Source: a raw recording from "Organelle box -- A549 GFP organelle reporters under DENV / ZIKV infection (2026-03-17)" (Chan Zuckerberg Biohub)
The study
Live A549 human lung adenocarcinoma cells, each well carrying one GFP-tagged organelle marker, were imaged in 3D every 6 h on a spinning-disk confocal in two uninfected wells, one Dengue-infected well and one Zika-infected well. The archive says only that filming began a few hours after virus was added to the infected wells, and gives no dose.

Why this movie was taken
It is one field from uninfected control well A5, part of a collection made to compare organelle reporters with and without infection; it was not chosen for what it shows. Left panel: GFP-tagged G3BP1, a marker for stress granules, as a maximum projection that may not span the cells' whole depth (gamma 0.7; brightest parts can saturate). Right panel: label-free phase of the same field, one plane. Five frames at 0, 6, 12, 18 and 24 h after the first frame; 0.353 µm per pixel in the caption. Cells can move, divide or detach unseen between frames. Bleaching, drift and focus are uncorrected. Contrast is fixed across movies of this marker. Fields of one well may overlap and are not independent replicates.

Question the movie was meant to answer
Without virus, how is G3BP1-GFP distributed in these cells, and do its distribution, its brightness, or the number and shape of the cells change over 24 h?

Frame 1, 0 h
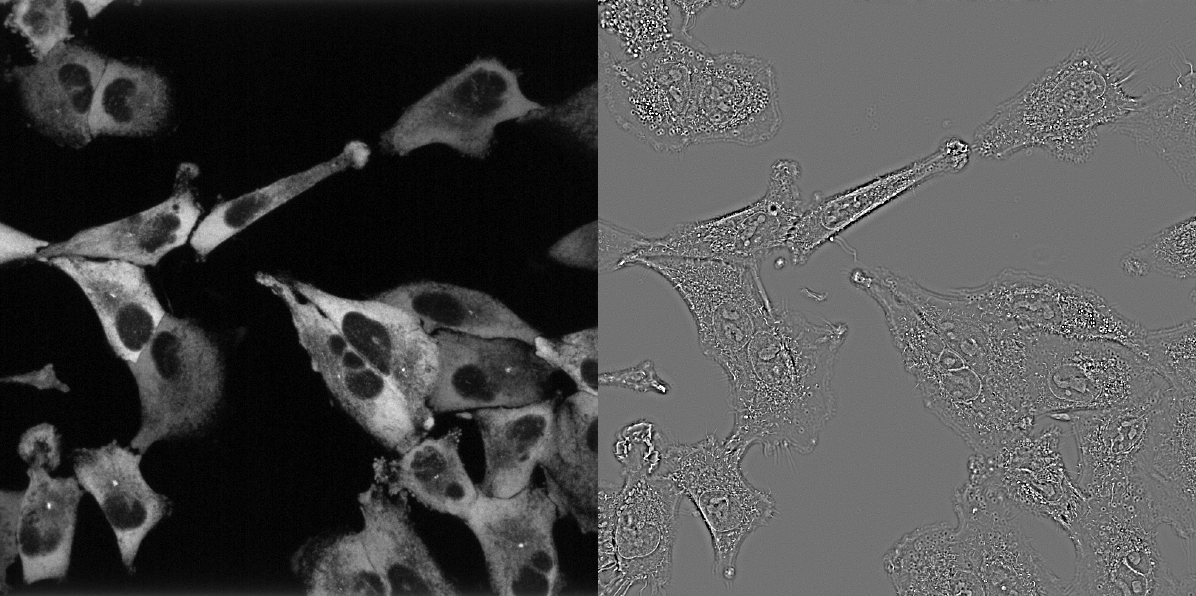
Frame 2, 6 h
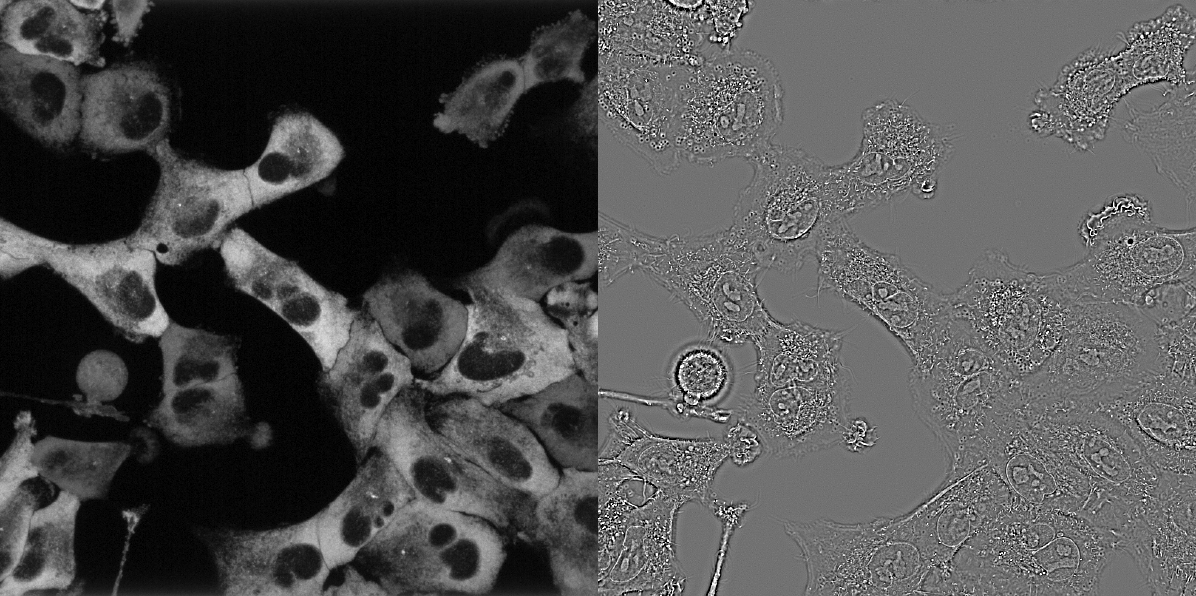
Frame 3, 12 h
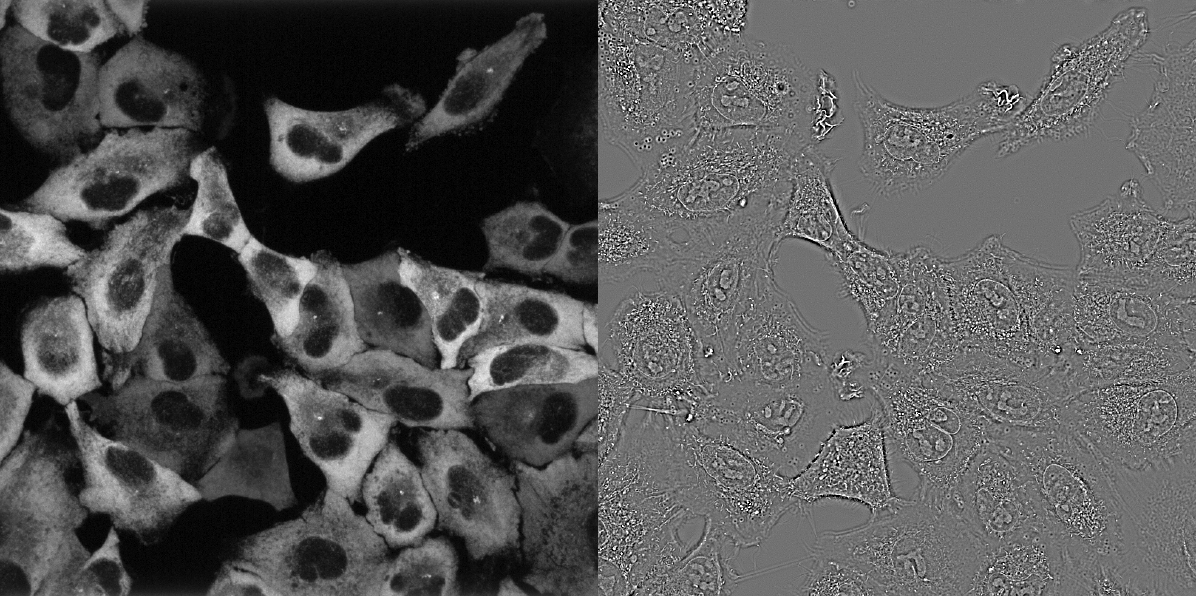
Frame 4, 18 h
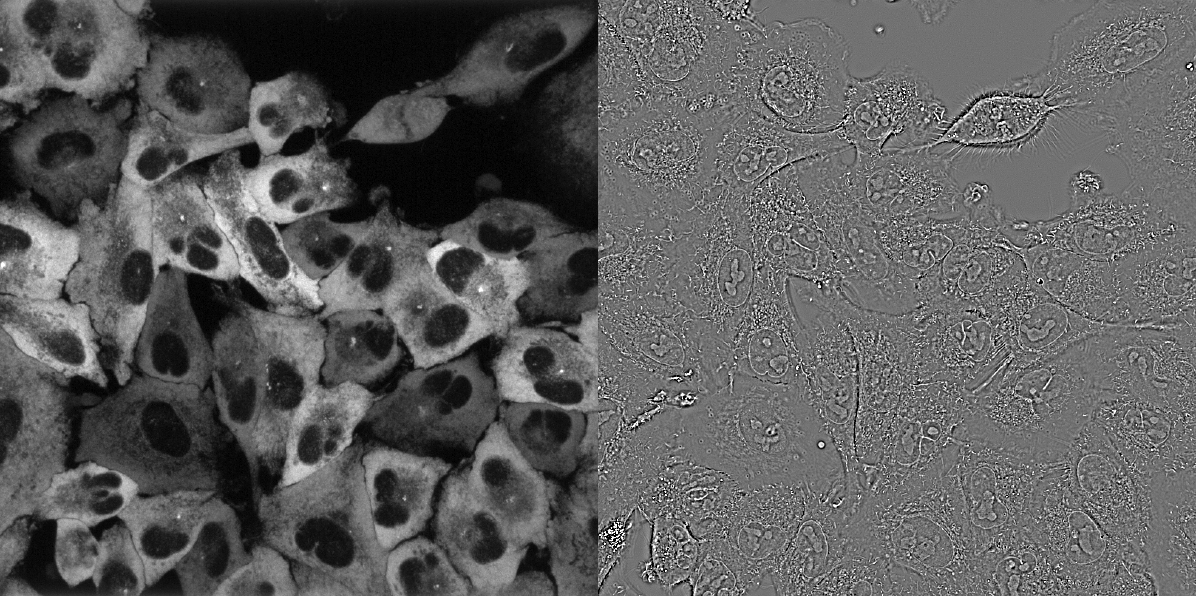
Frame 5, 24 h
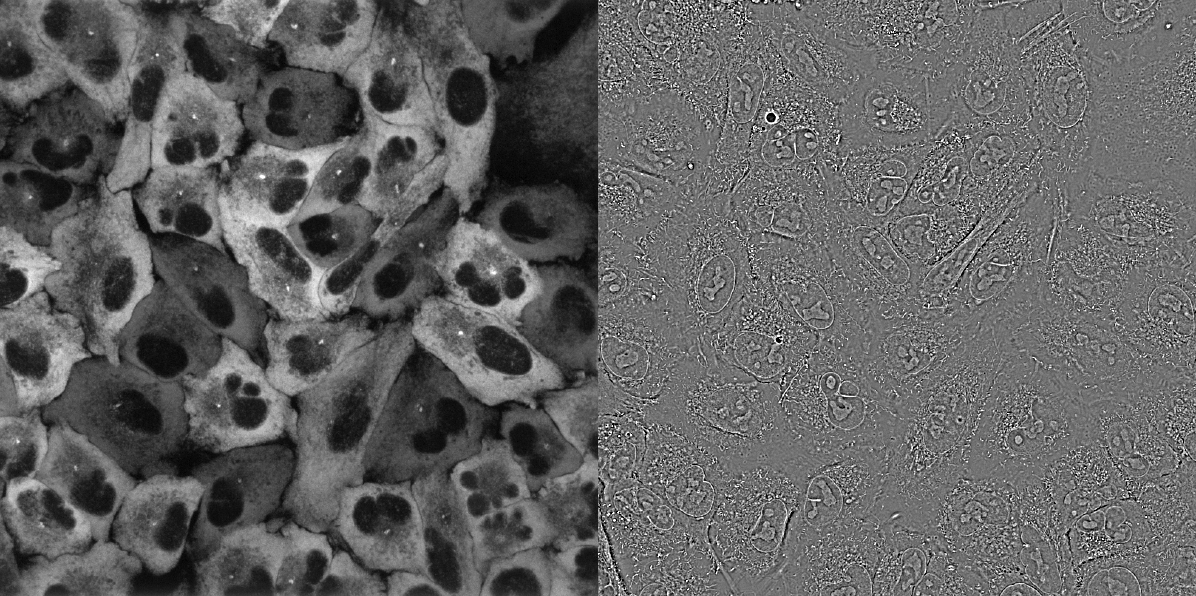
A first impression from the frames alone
Nuclei curve or split around the spot where the G3BP1 punctum sits. Seen: at 24 h a dim cell's crescent nucleus wraps a grainy zone with a punctum in its concavity. A crescent nucleus in a dim cell at the same place at 18 h has a brighter patch in its hollow but no equally distinct punctum, so this is probably the same cell. Nearby cells also carry a punctum facing a nuclear notch or lying near two or three nuclear profiles. Known: the centrosome and Golgi commonly occupy nuclear hollows. Inference: puncta and nuclear lobing, treated separately in the notes, may share a cause, with a centrosomal or organelle cluster both collecting reporter and indenting the nucleus. If so, some apparent multinucleation is lobing. Puncta also lie away from notches, so chance placement is possible.

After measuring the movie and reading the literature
Bright G3BP1 spot faces nuclear hollows
In still images of uninfected lung cancer cells, a bright G3BP1-GFP spot beside an irregular nucleus usually faces the hollow in that nucleus's outline (27 of 31 above chance), but at least one such hollow seems to come from flattening a 3D image, and what the spot is was not tested.

No available data can show what the spot is or whether it bends the nucleus: there is no centrosome, Golgi, lamin or DNA marker, no 3D stack and no microtubule drug. What can be tested is position in a flattened image.

In uninfected A549 cells G3BP1-GFP is mostly diffuse and excluded from the nucleus, and many cells also show one small bright punctum beside the nucleus. I compared how much of each spot's horizon is nucleus with points equally far from the same nucleus. In four fields from two wells at 24 h, 27 of 31 lobed nuclear groups ranked above chance (mean 0.80); rounder groups did not (16 of 34, mean 0.48). Ordinary grain beside lobed nuclei was near chance (0.53). The bias survived same-side controls and, weaker, erasing each spot before outlining (0.67-0.75). It survived removal of all hand exclusions (31 of 40) and appears in uncurated 12 h frames (13 of 18). All four fields lean the same way.

Several results narrow the claim. Only 12 of 71 spots lie inside the hull; most merely face a hollow. By bare angle, spots are as biased to the largest concavity in round nuclei as in lobed ones. One spot per group held for 65 of 68 curated groups but 66 of 84 at a lower threshold. Some lobed groups mix neighbouring nuclei.

Projection matters most. The example nucleus at 24 h does hold a punctum in its crescent. At 18 h, in what is probably but not certainly the same cell, phase shows a complete oval outline over the apparent hollow, so that hollow is probably cytoplasm above or below the nucleus. Elsewhere phase shows granules in the hollow or a concave rim (main x309,y116; x333,y236), so some hollows look real; many panels are unreadable. I did not count these blind.

The likeliest reading is a pericentrosomal spot (about 65%); active indentation is only one possibility (about 25%), beside projection and passive co-location. The geometry is known: in HL-60-bcl-2 cells the centrosomal region is often surrounded by nuclear lobes, and nocodazole prevents lobulation (PMC516025). Vimentin loss prevents induced dysmorphia in A549 (PMC11647624). What remains new is the G3BP1 label at this position; I found no such report in a title-and-abstract search, and the record has no paper. The archived 3D stack with pericentrin and lamin stains would settle identity and hollowing; brief microtubule depolymerisation would test cause.

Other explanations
1. Projection: cytoplasm thick around the centrosome lies over or under the nuclear edge, and the maximum projection draws it as a hollow next to the spot. For: the 18 h example cell has an oval outline in phase, and another (other3 x230,y350) looks oval too. Against: phase hollows in a few cells. Not excluded; about 35% as a main contributor. Erasing the spot does not test it.
2. Passive co-location: nuclei are irregular for other reasons and the centrosome settles in the hollow. For: vimentin gathers at nuclear concavities, and its loss largely prevents TGF-beta-induced dysmorphia in A549 (PMC11647624). About 35%.
3. Chance, distance or nuclear off-centring: disfavoured by matched controls and by grain beside lobed nuclei, though the angle test shows ordinary cell asymmetry contributes. About 5% as full explanation.
4. Segmentation: merged neighbours or gaps inflate lobing. Seen in some panels; the effect persists for single components, weaker.
5. What the spot is: an aggresome, GFP aggregate or small granule near the microtubule centre is not separable from true centrosomal labelling.
6. True multinucleation for separate profiles: not excluded; only GFP exclusion was used.

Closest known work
Nearest, PMC516025 (opened passages): in RA-treated HL-60-bcl-2 cells the gamma-tubulin-marked centrosomal region is often surrounded by nuclear lobes; nocodazole prevents lobulation; dynein-microtubule invagination is proposed. Same geometry and proposed cause. Left as new: only that a G3BP1-GFP spot in uninfected A549 has this position.
PMC11647624 (opened passages): vimentin accumulates at concavities of MDA-MB-231 nuclei; its loss largely prevents induced dysmorphia in A549. No G3BP1 in the passages read.
PMC4350100 (opened passages): YB-1 knockdown gives lobulated nuclei through misplaced non-centrosomal microtubules; my find for G3BP and stress granule returned no passage.
PMC9033585 (abstract only): aggresomes assemble at the centrosome.
No search result described a centrosomal G3BP1 spot in unstressed cells; title-and-abstract search only.

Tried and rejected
Dropped from the first draft: the suggestion that one cell's hollow changed sides with the spot, because phase shows an oval nucleus at 18 h. Dropped: 'crescents are single bent nuclei'. First segmentations filled hollows and gave hundreds of false spots and were rebuilt. Angle to the largest concavity did not separate lobed from round nuclei. Infected movies rejected for the one-spot test. Tracking not attempted because of 6 h gaps.

